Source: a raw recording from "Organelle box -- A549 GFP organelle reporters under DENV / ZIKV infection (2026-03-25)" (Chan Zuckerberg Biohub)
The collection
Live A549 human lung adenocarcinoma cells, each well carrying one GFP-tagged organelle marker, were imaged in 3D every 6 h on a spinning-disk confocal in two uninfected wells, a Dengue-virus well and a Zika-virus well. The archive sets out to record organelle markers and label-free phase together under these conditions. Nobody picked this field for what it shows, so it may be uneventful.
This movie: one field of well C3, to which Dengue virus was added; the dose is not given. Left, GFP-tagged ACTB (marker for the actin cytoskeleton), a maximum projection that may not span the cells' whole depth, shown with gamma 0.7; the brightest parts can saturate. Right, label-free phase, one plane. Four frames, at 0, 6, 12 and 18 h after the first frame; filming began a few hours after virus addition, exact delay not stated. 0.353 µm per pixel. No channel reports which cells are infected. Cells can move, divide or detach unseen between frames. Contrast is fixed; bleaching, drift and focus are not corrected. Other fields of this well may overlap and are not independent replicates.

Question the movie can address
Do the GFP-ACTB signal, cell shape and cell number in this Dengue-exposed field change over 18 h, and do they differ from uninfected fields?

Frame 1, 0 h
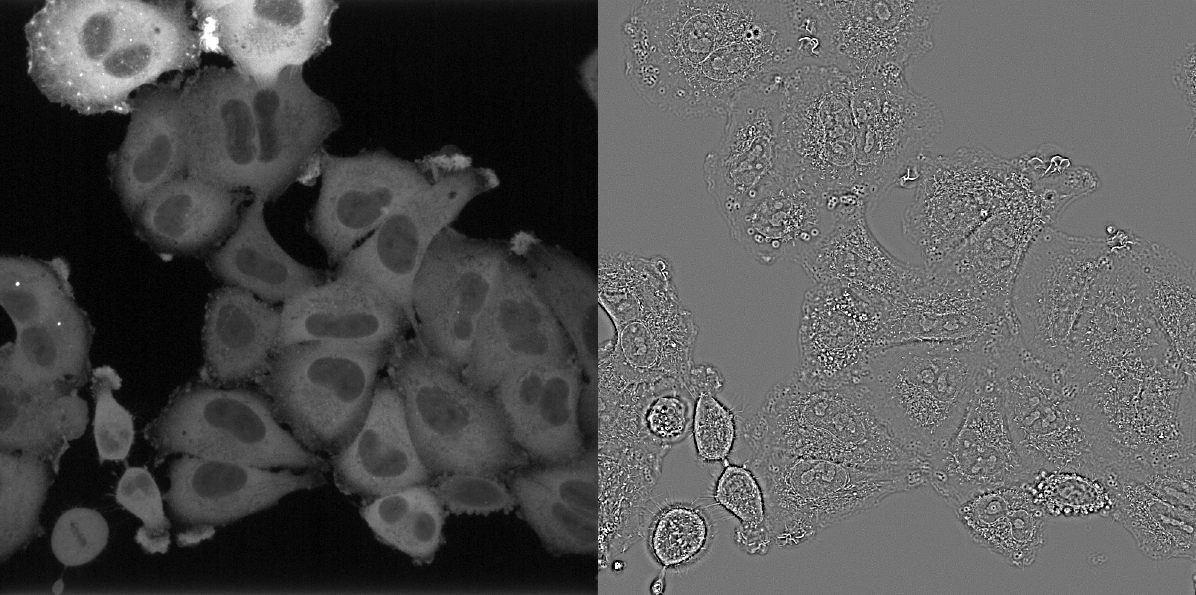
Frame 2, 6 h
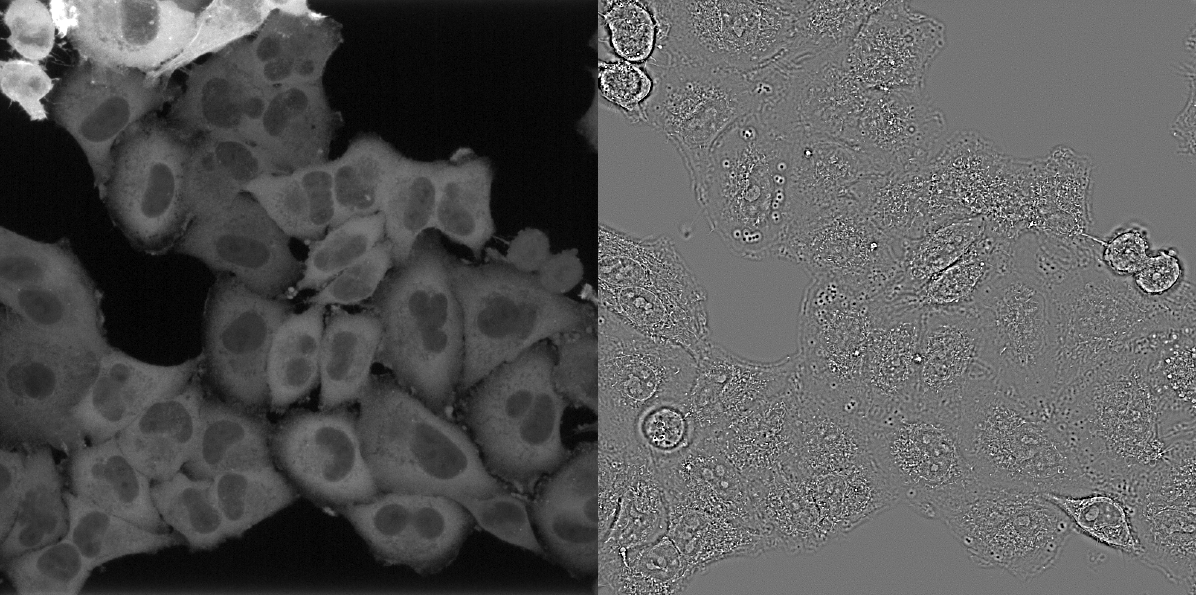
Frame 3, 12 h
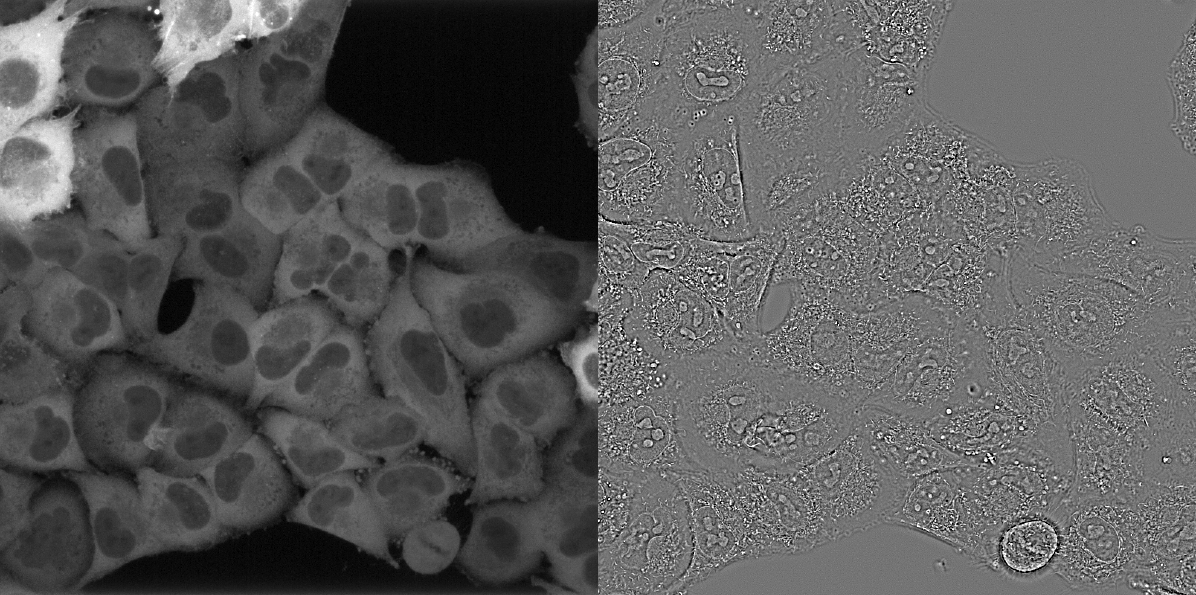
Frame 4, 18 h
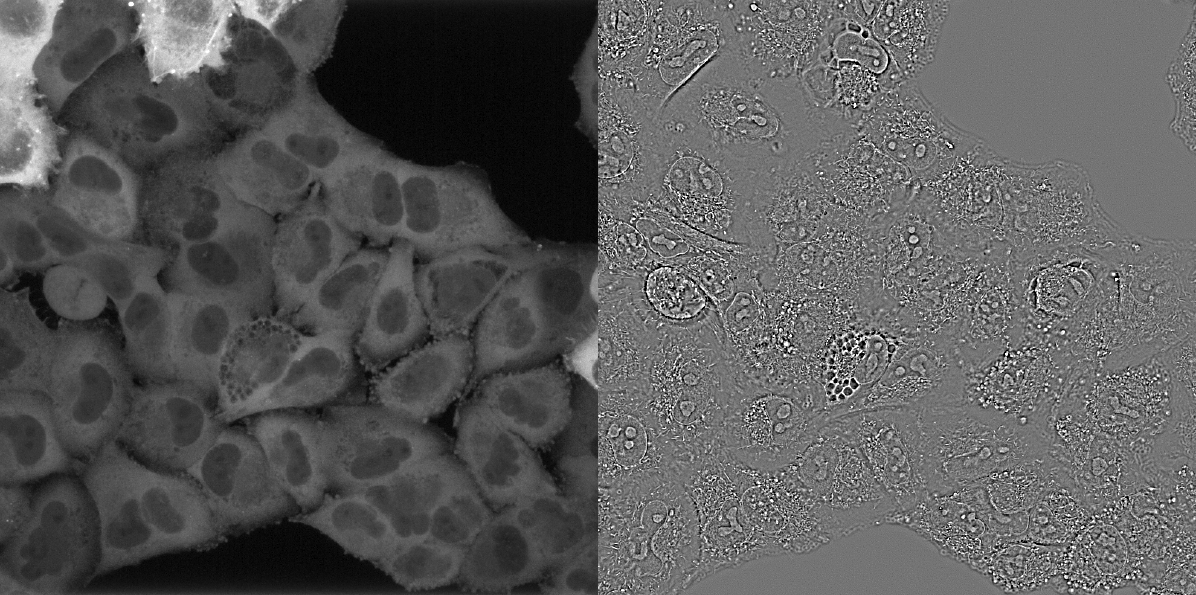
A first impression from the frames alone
One cell fills with ACTB-excluding round compartments within 6 h while its neighbours stay intact. At 18 h many round compartments, roughly 1.5-3 µm across, exclude GFP-ACTB and stand out sharply in phase. They form an arc along one side of the cell, outside a rounded central region. None are visible in that area at 12 h. The cell stays attached, and its close neighbour with a curved nucleus is not vacuolated. Zika-infected cells are known to vacuolate with ER remodelling (PMC7508361), and similar cells occur in this archive's Zika well. Swollen ER, swollen endosomes or lysosomes, macropinosomes and uninfected stress all remain possible. The abrupt, single-cell onset suggests a threshold event rather than a field-wide change.

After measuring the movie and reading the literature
Bubble-filled cells appear late in a dengue-exposed field
By 18 hours of filming, two cells and probably a third in one dengue-exposed field of human lung cells had filled with clear compartments, as had several cells in two Zika fields, but another dengue field had no clear case, so a link to dengue is unproven.

What cannot be settled comes first: no channel marks infected cells or names the compartments, no z-stack was available, and the only other dengue field opened has no clear case. What follows is a morphological association.

By 18 h a cell in the middle of this dengue-exposed sheet has an arc of round compartments, about 1.5-3 µm wide by eye, dark in phase, bright-walled and poor in GFP-ACTB. Strongly phase-dark pixels in the window go 18, 1, 0, 395 over four frames. Two channels agree, and a maximum projection tends to fill holes rather than make them. It could, with the single phase plane, have hidden compartments at 12 h, so the onset is less certain than the end state. The neighbouring cell, probably its partner at 6 and 12 h, has none.

'One cell' is wrong. A second cell, at the top, has its nucleus wrapped in large scalloped clear compartments, and a third, right of centre, probably belongs with them. Six-hour sampling cannot show a threshold.

Clear cases at 18 h occur in 3 of 4 virus fields and 0 of 2 uninfected fields. Dengue contributes 1 of 2, and that field was picked for this very cell; unselected, dengue is 0 of 1 and Zika 2 of 2. Among frame-4 tiles I called 7 of 16 virus and 0 of 8 uninfected clearly vacuolated, but not fully blind. Against specificity, pixels dark in both channels rise almost as much in the negative dengue field (33 to 60 per 10,000) as here (44 to 85), rise from 37 to 52 in an uninfected field, and are already 79 in the first frame of ZIKV_3. One uninfected cell carries a few vacuoles that barely exclude GFP. An apparently dying uninfected cell scores nearly as high in a phase-dark cluster count, 9 against 12.

The likeliest reading is virus-associated vacuolation, about 55% for dengue in these cells, with swollen ER the leading candidate because compartments hug the nucleus in the top cell. That identity is inference; endosomes, lysosomes or macropinosomes fit the central cell as well.

The nearest paper I opened, PMC10476378, found vacuolized cells and enlarged ER in dengue-3-infected glioblastoma cells by electron microscopy. Zika vacuolation is well established. Left as new is only the live A549 setting and the change between two frames; the key Zika paper could not be opened, and the record has no paper.

Verdict: a real change, wrongly called solitary; a plausible new case of a known kind whose cause is untested. Dengue antigen staining with an ER lumen marker, and blind counts in all 6 dengue and 15 uninfected fields, would decide it.

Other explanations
1. Vacuolation unrelated to infection (stress, dying cells, macropinosomes, lysosomes), about 40%. For: one uninfected A3 cell has about four or five phase-dark vacuoles at 18 h and some at 12 h; DENV_3 has no clear case; confluence rises with time. Against: that cell's vacuoles hardly exclude GFP, and no packed arc or nucleus-hugging compartment was seen in 2 uninfected fields.
2. Swollen endosomes, lysosomes or macropinosomes in infected cells: cannot be separated from ER with ACTB and phase alone. The nucleus-hugging compartments of the top cell lean towards ER; the separate round ones of the central cell do not.
3. Lipid droplets, about 3%: the compartments are phase-dark with bright walls, which is not expected of droplets (inference).
4. Imaging artefact, about 2%. A maximum projection tends to fill in small holes rather than create them, so the GFP voids are unlikely to come from projection. It could have hidden compartments at 12 h, and the single phase plane could have missed them, so part of the apparent onset could be a change of plane. Excerpting matters too: the field was singled out for this cell.
5. Threshold event: not testable at 6 h spacing.

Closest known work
Nearest opened: PMC10476378, dengue-3 isolate MG-20 in U251 glioblastoma cells: electron microscopy showed several vacuolized cells, hypertrophic ER and enlarged vesicles; another isolate gave no cytopathic effect by optical microscopy. Same: dengue, vacuolation. Differs: cell type, fixed cells, days after infection; the authors read it as suggestive of apoptosis. What is left as new: only the live A549 setting and the change between two frames, if these cells are infected.
PMC7508361 (opened): Zika in human myoblasts, paraptosis-like vacuolation with ER changes; different virus and cell.
PMC6971992 (opened): review; ER-derived Zika vacuoles by time-lapse and electron microscopy, citing Monel 2017.
PMC5470047, Monel 2017 (tried, not in the open collection): whether it tested dengue could not be checked.
PMC9555206 (opened): Zika vacuoles in neural progenitors, in 88% of infected cells examined.
PMC6631216 (opened): dengue-infected mouse brain with dilated ER; human hepatocyte vacuolization.
PMC8121593 (abstract only): dengue exposure vacuolates monocytic phagocytes in whole blood.
PMC10754076 (opened): Zika concentrates ER in a perinuclear replication compartment; relevance to these cells untested.

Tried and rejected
GFP-dark blob count, whole field: unspecific, uninfected fields score like infected ones; dropped.
Phase-dark round components: frame-4 counts are 20 here, 4 in DENV_3, 8 and 12 uninfected, 22 and 51 in Zika; uninfected2_5 reaches 16 in frame 3 with a cluster of 9 on a blebbing, apparently dying cell, close to the 12 of the cell under test. It detects the known cell but is not specific.
Co-dark pixel score: found the known cell as the top tile of frame 4, but rises similarly in DENV_3 (33 to 60, 1.8-fold) as here (44 to 85, 1.9-fold) and also picks up mitotic rims and gaps.
Phase contrast differs between fields: ZIKV_3 has higher median local SD in all frames (36-46) than the others (22-33), so Zika scores are inflated by more than vacuoles.
Tile scoring: only partly blind; a sparse vacuolated uninfected tile was called weak, not positive. A few small dark spots in one elongated DENV_3 cell at 18 h were not resolved. Not tested: the remaining Dengue and uninfected fields (limit of 5 movies), or whether the juxtanuclear GFP-poor zone at 12 h predicts vacuolation.

